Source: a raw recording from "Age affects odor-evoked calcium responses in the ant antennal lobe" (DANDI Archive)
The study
The authors image odour-evoked calcium in the antennal lobe of living clonal raider ants (Ooceraea biroi), about two weeks old (nurse-like) or two months old (forager-like), to ask whether odour coding differs with age. Ants received five general odorants and two alarm pheromones at 3% or 48% in paraffin oil, or the solvent.

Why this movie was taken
It is one recording of that collection, not chosen for what it shows: a 15-day-old worker given 3% 4-methyl-3-heptanol (alarm pheromone), triggered from 2.4 to 7.4 s. GCaMP6s in Orco-positive olfactory sensory neurons reports calcium in their axons in the glomeruli. Two-photon, right lobe; up is lateral, right is anterior. Top row: mean of 4 planes 25-70 µm deep; bottom row: mean of 4 planes 85-130 µm deep. Left: fluorescence, contrast set per row. Right: change (dF/F) from the first 3 volumes; dark grey none, brighter a rise, darker a fall. 40 volumes, 1.21 s apart, 0-47.18 s; 0.385 µm per pixel. Only 8 of 33 planes are used, so some glomeruli are missed. Planes are aligned in x and y only: depth shifts can cause flicker or lobe-wide mottling, and bleaching slow dimming.

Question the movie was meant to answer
Does calcium in the lobe change around the odour, and if so where, when and for how long?

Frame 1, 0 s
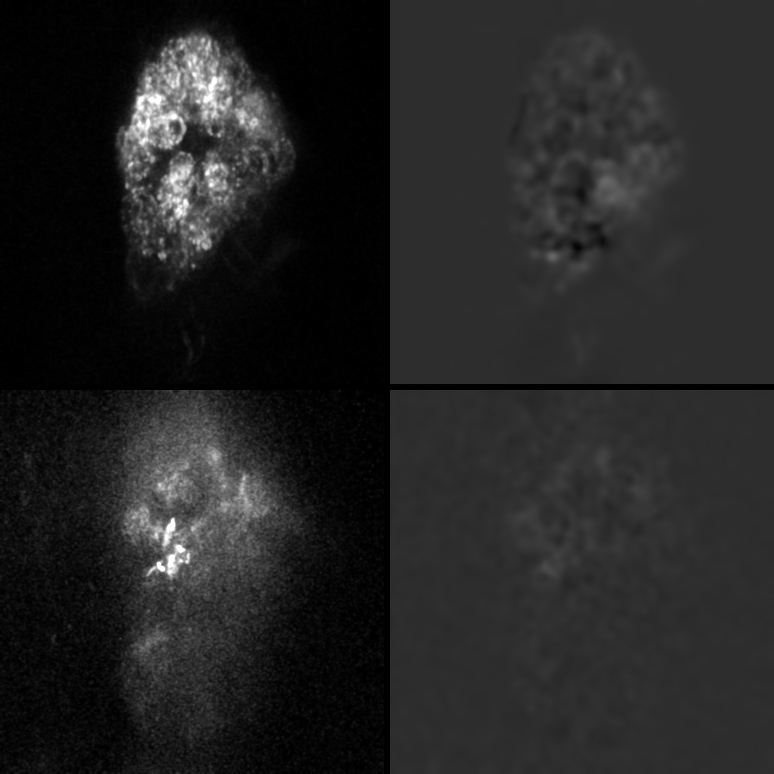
The antennal lobe is the ant's first olfactory relay. Sensory neurons in the antenna send axons here, where they synapse onto projection neurons and local interneurons in ball-like glomeruli. In insects generally, neurons expressing the same receptor converge on the same glomerulus, so an odour's identity becomes a spatial pattern of active glomeruli; clonal raider ants have about 500. Odorant opens the receptor-Orco channels, spikes reach the axon terminals, and calcium entering there brightens GCaMP6s. The experiment asks which terminals 4-methyl-3-heptanol recruits, and for how long.

The lobe is now at rest, 2.4 s before the odour trigger. In the shallow planes, sensory axon terminals fill tightly packed glomeruli, some with a bright rim around a dimmer core, probably because the axons branch mainly in the outer shell. The dark gap among them is probably neuropil or tracts with few labelled axons. The deeper lobe gives weaker, hazier signal, partly from light scatter; its few intense strands could be axon bundles or autofluorescent tissue. Small rises toward the anterior side and falls medially cannot be odour responses. This frame belongs to the baseline, so they reflect spontaneous activity or slight depth movement, and set the background a real response must exceed.

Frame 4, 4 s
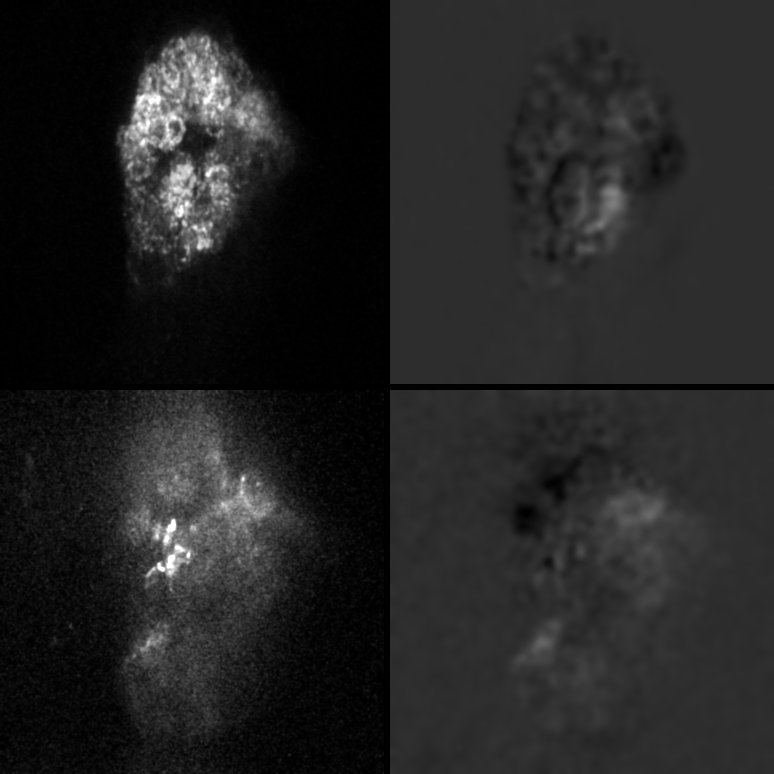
The brain has probably shifted in depth within about a second of the odour trigger, so this first post-trigger volume doesn't yet show a clear calcium response. Rises and falls appear together at both depths. The shallow glomeruli at the anterior tip fade, and deep glomeruli on the posterior side dim by 15-20% while anterior and medial tissue brightens by a similar amount. The lobe was already moving before the odour: faint strands outside it at 0 s have gone by 1 s, and the shallow glomeruli change visibly between those two volumes. Presynaptic inhibition could lower calcium in sensory terminals, but it wouldn't move tissue outside the lobe. The ant may be reacting to the pheromone or airflow now, but ordinary body movement is enough to explain the shift.

The best candidate for a real response is a shallow, anteromedial group of glomeruli, which rises by about 20%. Calcium entering the terminals could contribute, but the same group stood as far above baseline at 0 s, before any odour, and the rise borders falling signal, so activation remains unproven.

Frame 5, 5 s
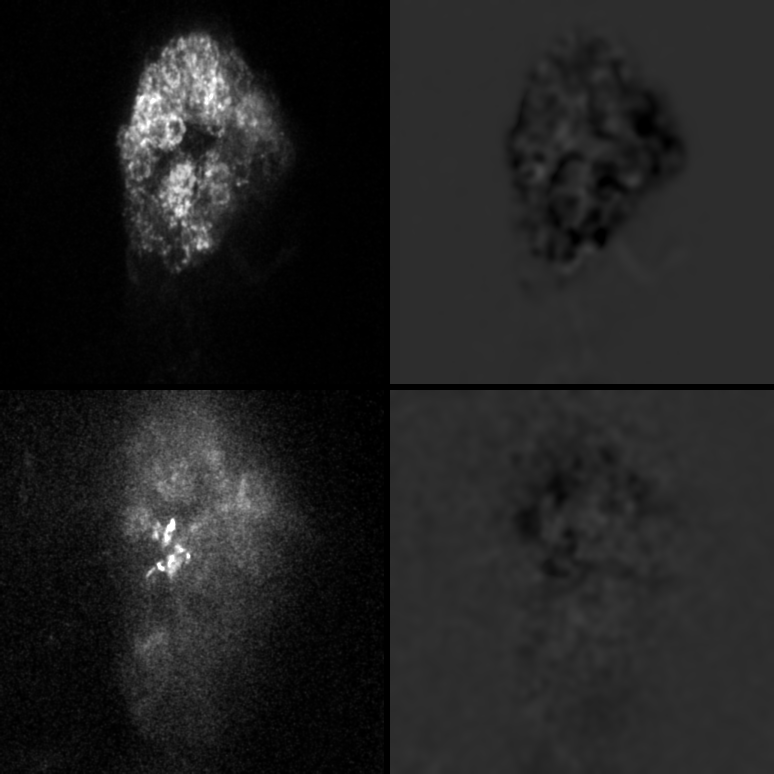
The sensory terminals still show no sustained calcium response, although the odour valve should be open. The anteromedial glomeruli that were the best candidate have lost their rise within one volume and now lie about 17% below baseline. GCaMP6s usually takes about a second or more to decay after a strong response, so falling calcium alone would hardly erase the signal this fast or take it below rest, unless the response was very brief and movement then masked it. The deep anterior rise disappears at the same time, which weakens the case for activation and favours the brain moving again in depth.

The anatomy agrees: the anteromedial glomeruli are redrawn as dimmer outlines, the medial tip has changed shape, and the faint thin strand outside the lobe, perhaps a nerve or trachea, is back in view as it was at 0 s. Falls along the anterior and medial margins are therefore probably tissue leaving the imaged planes, though presynaptic inhibition could contribute.

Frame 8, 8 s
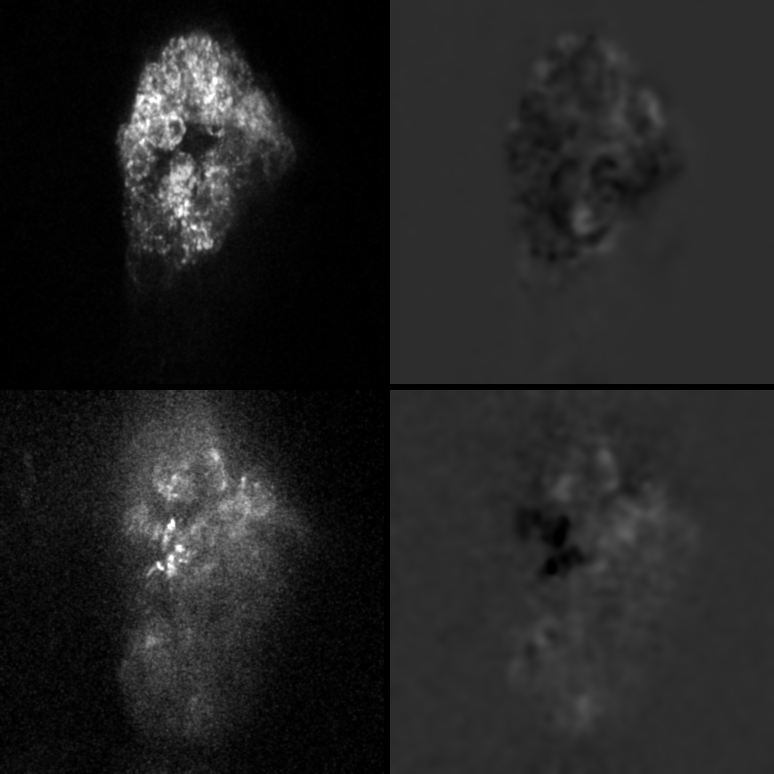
The sensory terminals still give no calcium rise that can be separated from movement, although this interval covers the second half of the odour pulse and its end at 7.4 s. The brain probably keeps shifting in depth. Deep anterior tissue brightens weakly at 6 s, loses most of that rise at 7 s, then brightens more strongly at 8 s along with lateral glomeruli and a medial spot. These lateral glomeruli gain sharper outlines just as the intense central strands dim steeply, so different tissue is probably entering and leaving the planes. Some calcium entry could be hidden in the deep rise, including a late response, but its stop-start course argues against one steady odour response.

The better candidate is now a small shallow glomerular patch on the medial side, which rises at 7 s and stays up at 8 s. Persistence over two volumes fits GCaMP6s in active terminals, but falling signal surrounds the patch, so displacement could also explain it. Whether it decays smoothly after the odour will be a useful test.

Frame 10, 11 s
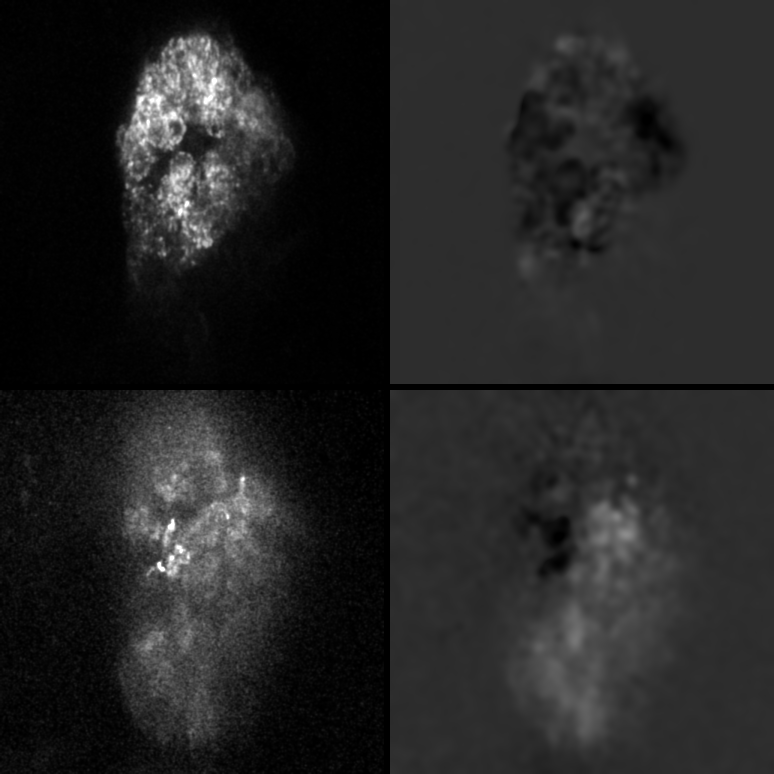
The deep lobe is brightening broadly rather than in a few glomeruli, now 2-4 s after the odour pulse, and movement in depth is still the likelier cause. The deep medial lobe climbs from about 20% above baseline at 8 s to nearly 70% at 11 s, and the anterior-central lobe follows. The shallow anterior glomeruli fall by about 20% in the same volumes, as they would if anterior tissue sank and the deep planes sampled brighter tissue from above. Sinking of the whole lobe doesn't fit, however, because a new patch at the posterior end of the shallow medial tip rises in step with the deep lobe. A tilt would fit better. New curved glomerular borders appear in the deep lobe, while the lateral glomeruli that brightened at 8 s lose their rise. Late calcium entry, perhaps from lingering odour, could contribute, but the diffuse spread argues against activation of only a few glomeruli.

The shallow medial patch stays about 20% above baseline, changes shape and shows no clear decay. That persistence is compatible with prolonged terminal activity or with a lasting displacement, so the decay test remains unresolved.

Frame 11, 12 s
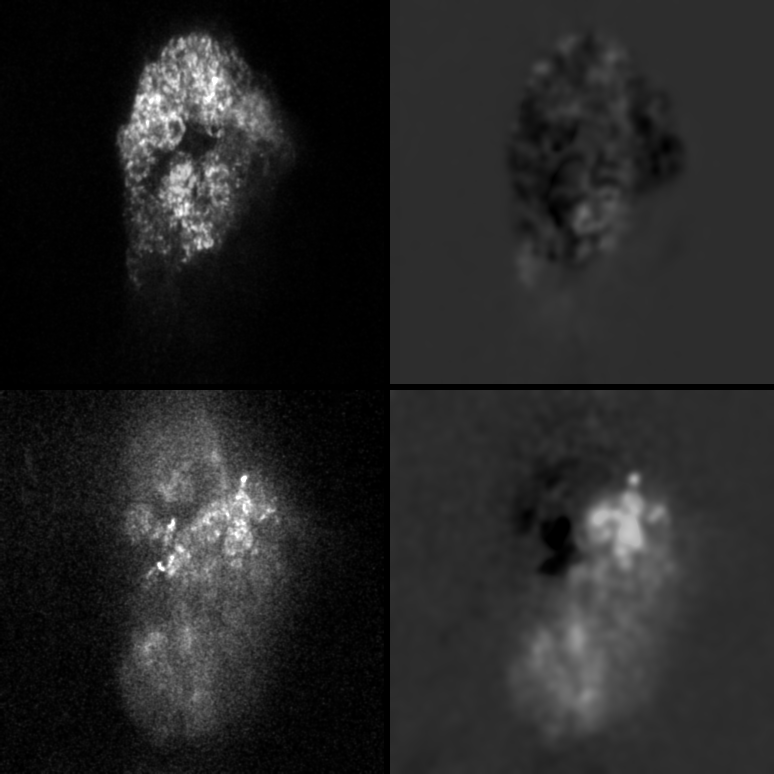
The deep anterior lobe now shows the strongest rise so far, about double its baseline, but moving tissue explains this jump better than odour-driven calcium, because it comes about 5 s after the odour pulse ended. At 11 s this region held a soft, diffuse rise. One volume later it holds coarse bright grains and short strands, and the rise takes their branched outline. The grains lie below an oblique border running back toward the intense central strands, which dim further, so the lobe may have tilted, bringing one part of a bright axon bundle or autofluorescent tissue into the planes as another part leaves. Late activity in those axons could add to the rise, since terminals too dim to see at rest would also come into view if their calcium rose.

The deep medial lobe also climbs further, to over 90% above baseline, and the patch at the shallow medial tip keeps pace, so the anterior jump rides on a broader, slower increase. The older shallow medial patch persists but is now ring-like, amid mottled falls across much of the shallow lobe, which favours displacement over prolonged activity of one glomerulus.

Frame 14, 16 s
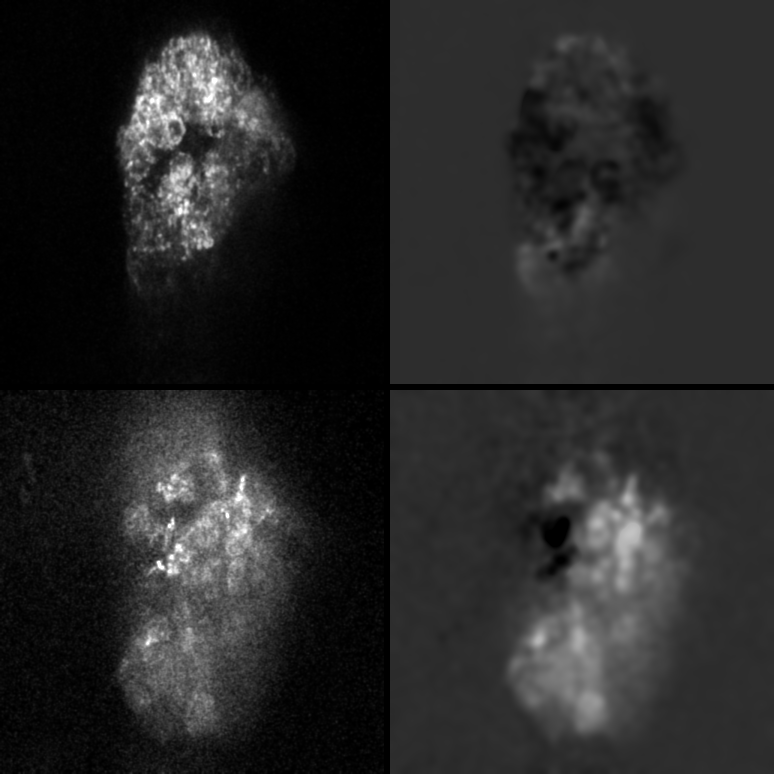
The lobe seems to be rocking between depths on top of a broad rise that has not yet begun to fade, now 5-9 s after the odour ended. Deep lateral glomeruli emerge at 13 s, weaken at 15 s and return brighter and more sharply outlined at 16 s. The deep medial lobe also looks more sharply bounded at 13 and 16 s than at 12 and 15 s. Shared toggling in separate regions fits tissue re-entering the planes, probably through body or gut movement, better than GCaMP6s decay in independent axons.

The deep anterior grains lose about a third of their rise by 13 s, but the region stays raised as rounded outlines and strands. By 16 s the medial rise is its strongest yet, about 130%, and includes a round, glomerulus-sized spot at the medial tip. Late terminal activity there is possible, but the newly visible borders favour displacement.

The shallow medial patch narrows to a streak but stays about 25% above baseline, and the patch at the posterior end of the shallow medial tip nearly doubles its signal by 16 s. Shallow and deep medial tissue therefore rise together, well after the pulse, which points to one common cause.

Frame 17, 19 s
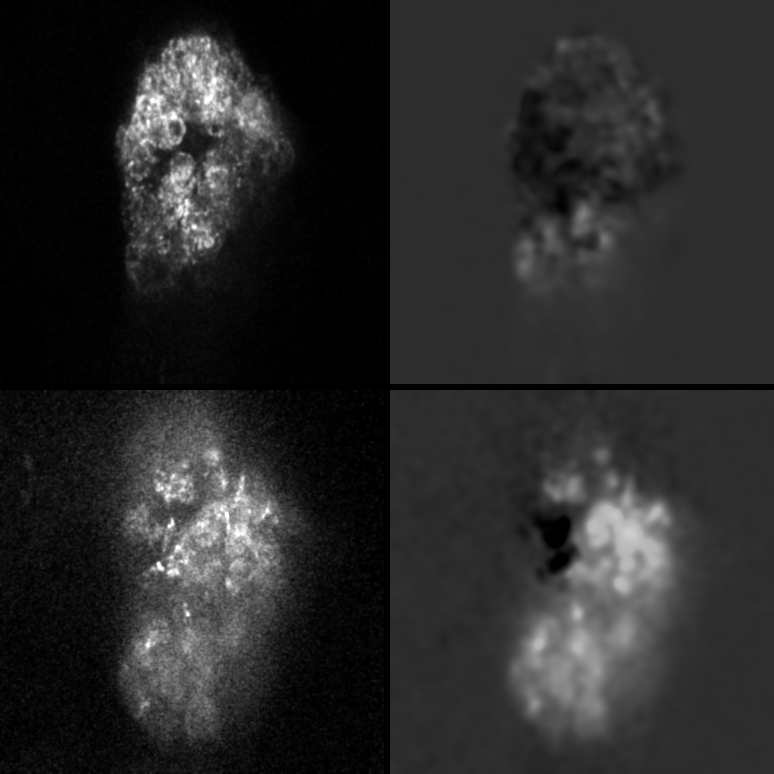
The lobe is still shifting about 9-12 s after the odour ended, but a single sinking movement no longer explains both depths. By 19 s the shallow anterior glomeruli, which lay more than 20% below baseline at 17-18 s, recover to near or slightly above it, while the deep anterior rise stays strong and spreads toward the anterior edge. Tilting or uneven stretching could separate the layers, as could motion between scanning one depth and the next. Sustained calcium in deep anterior terminals is also possible, but this rise strengthens at 17 s, eases at 18 s and broadens at 19 s as new rounded borders and strands appear.

Displacement is clearer elsewhere. The deep lateral glomeruli lose their rise at 17 s and regain it by 19 s, together with the shallow anterior glomeruli, and the round medial-tip spot disappears within one volume, rather fast for GCaMP6s decay. In the shallow medial lobe, the patches at the medial tip that have been climbing since about 10 s now stand at more than double their baseline, in step with the deep medial lobe. Their slow growth after the pulse doesn't mark an odour onset.

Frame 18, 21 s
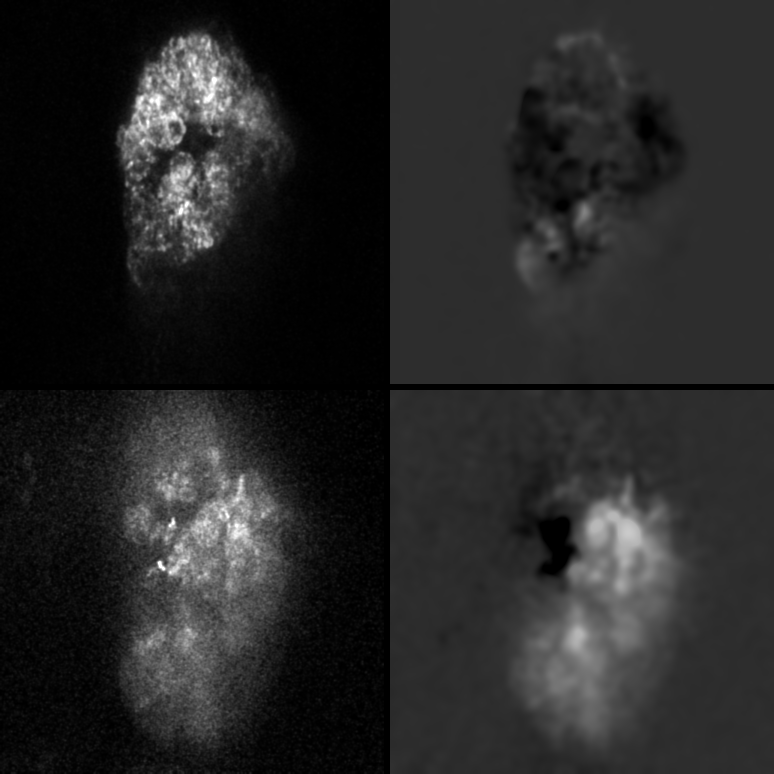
The lobe probably shifts in depth again, about 13 s after the odour ended, because widely separated terminals change together within one volume. The shallow anterior glomeruli, back near baseline at 19 s, fall steeply and dim in the fluorescence, while the deep lateral glomeruli lose most of their rise. Across the deep lobe, fine grains and glomerular borders blur into smoother haze. Falling calcium would dim terminals but shouldn't remove their structure, so this fits sharply labelled tissue leaving the planes, or motion during the scan.

The deep anterior core is steadier: its two raised patches joined by an arch keep nearly the same shape while the medial rise shrinks by almost a third. Lasting calcium in those terminals remains possible, but a maintained displacement would look the same, and the rise built up mostly after the odour. A central-medial deep spot stands out because it holds its level while tissue around it dims. It has been raised since about 10 s, so it belongs to the same slow rise and can't be assigned to the odour on its own.

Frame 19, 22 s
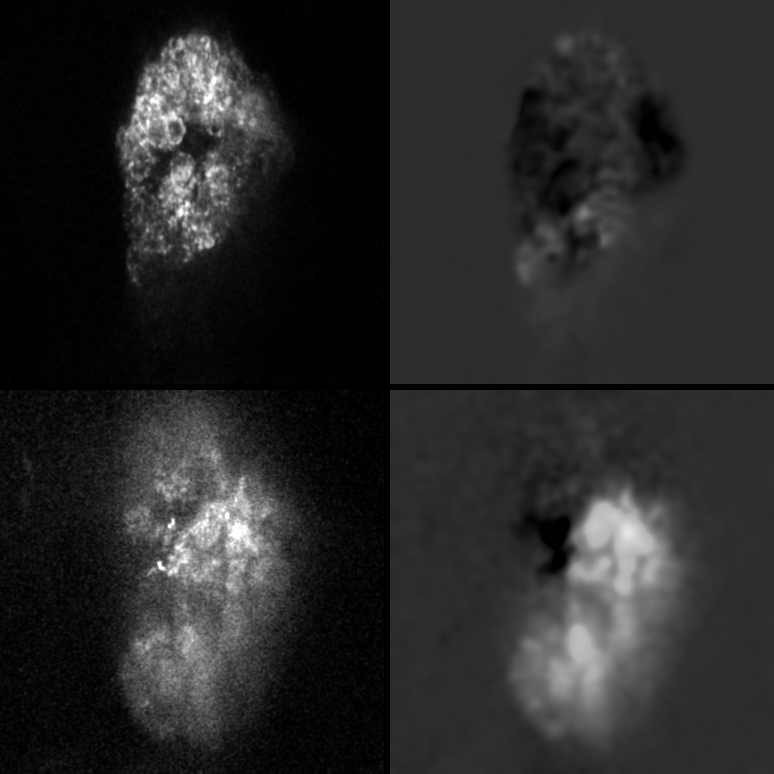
The deep lobe has probably moved again, bringing brightly labelled axons back into the planes about 14 s after the odour ended. The deep anterior rise jumps within one volume to one of its strongest levels, and its two patches and arch merge into a thick band with short branches. Coarse grains and strands return in the same place, reversing the blur at 21 s, while the shallow anterior glomeruli fall a little further. This opposition again fits anterior tissue sinking, as proposed at 11 s. The jump also means the deep core isn't as steady as it looked at 21 s.

The central-medial deep spot has grown into a glomerulus-sized oval, making it a better candidate for spontaneous terminal activity than before. But its outline sharpens and neighbouring medial tissue rises with it, so displacement remains likelier. Fine ripples across the shallow anteromedial glomeruli probably mark motion during the scan, not calcium.

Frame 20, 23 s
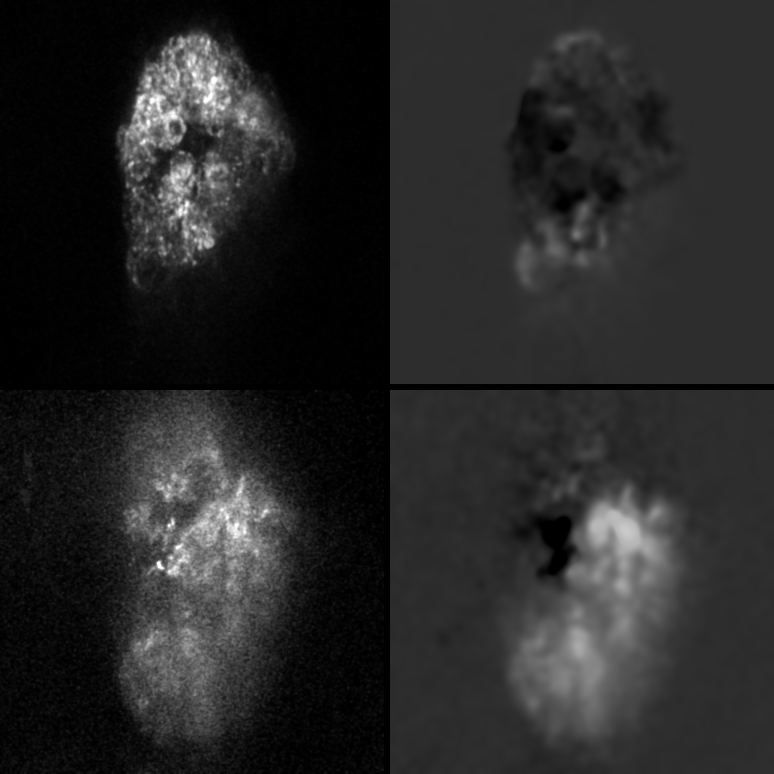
The anterior lobe probably moves partly back toward its earlier depth, about 16 s after the odour ended, so the jump at 22 s was a one-volume excursion on top of the slower deep rise, which remains at about double its baseline. The shallow anterior glomeruli recover much of their fall and regain rounded outlines at the tip, while the deep anterior rise weakens and its thick band thins back to an arch with short branches. This reciprocal change is what partial reversal of the sinking would produce; GCaMP6s decay could dim the deep axons but wouldn't restore the shallow glomeruli at the same time.

The central-medial oval fades into a diffuse medial rise within one volume and loses its sharp outline, which weakens it as spontaneous terminal activity, though a brief event remains possible. The movement isn't a complete return: a rimmed glomerulus appears at the shallow medial tip, shallow central glomeruli fall further, and faint ring-like rises emerge in the deep lateral lobe, so the tissue is probably tilting or deforming.

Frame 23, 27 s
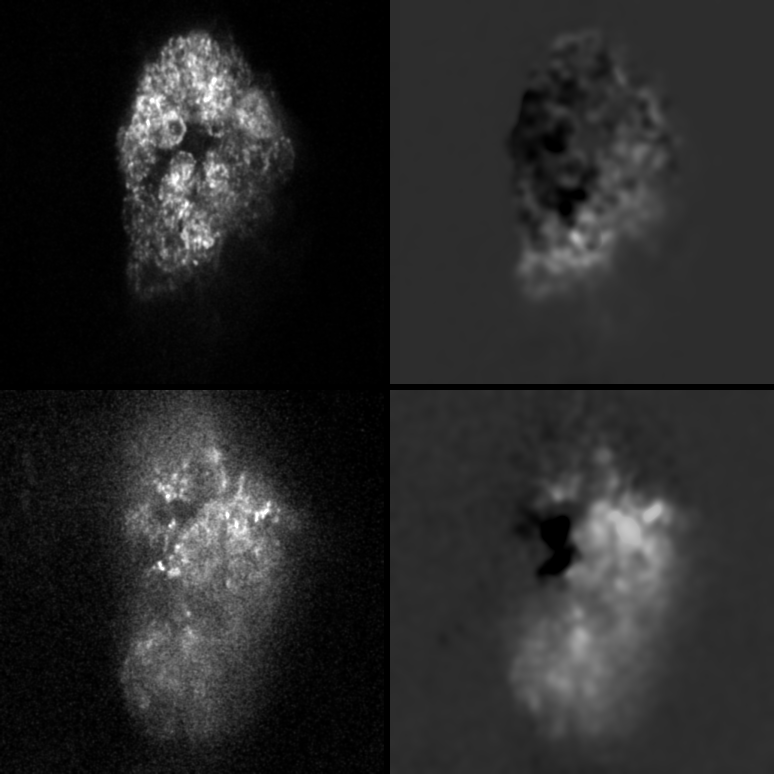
The lobe is probably still rocking in depth, and 19 s after the odour ended the shallow anteromedial glomeruli rise without any new odour pulse. The shallow anterior terminals fall further at 24 s, return near baseline at 25 s, then join a mottled rise along the anterior and medial margins by 27 s. Calcium could enter many terminals at once, but the rimmed glomerulus at the medial tip loses its outline over the same interval, so displacement fits better. This rise overlaps the region that was the best candidate at 4 s, which further weakens that candidate.

The deep anterior rise stays strong through 25 s, even as the shallow terminals recover, so the two depths don't simply mirror each other. By 27 s the rise has eased and its arch has broken up, while a compact, rod-like strand stands out at the anterior edge and lateral grains sharpen. These shapes suggest axon bundles or other bright tissue entering the planes, though local activity can't be excluded.

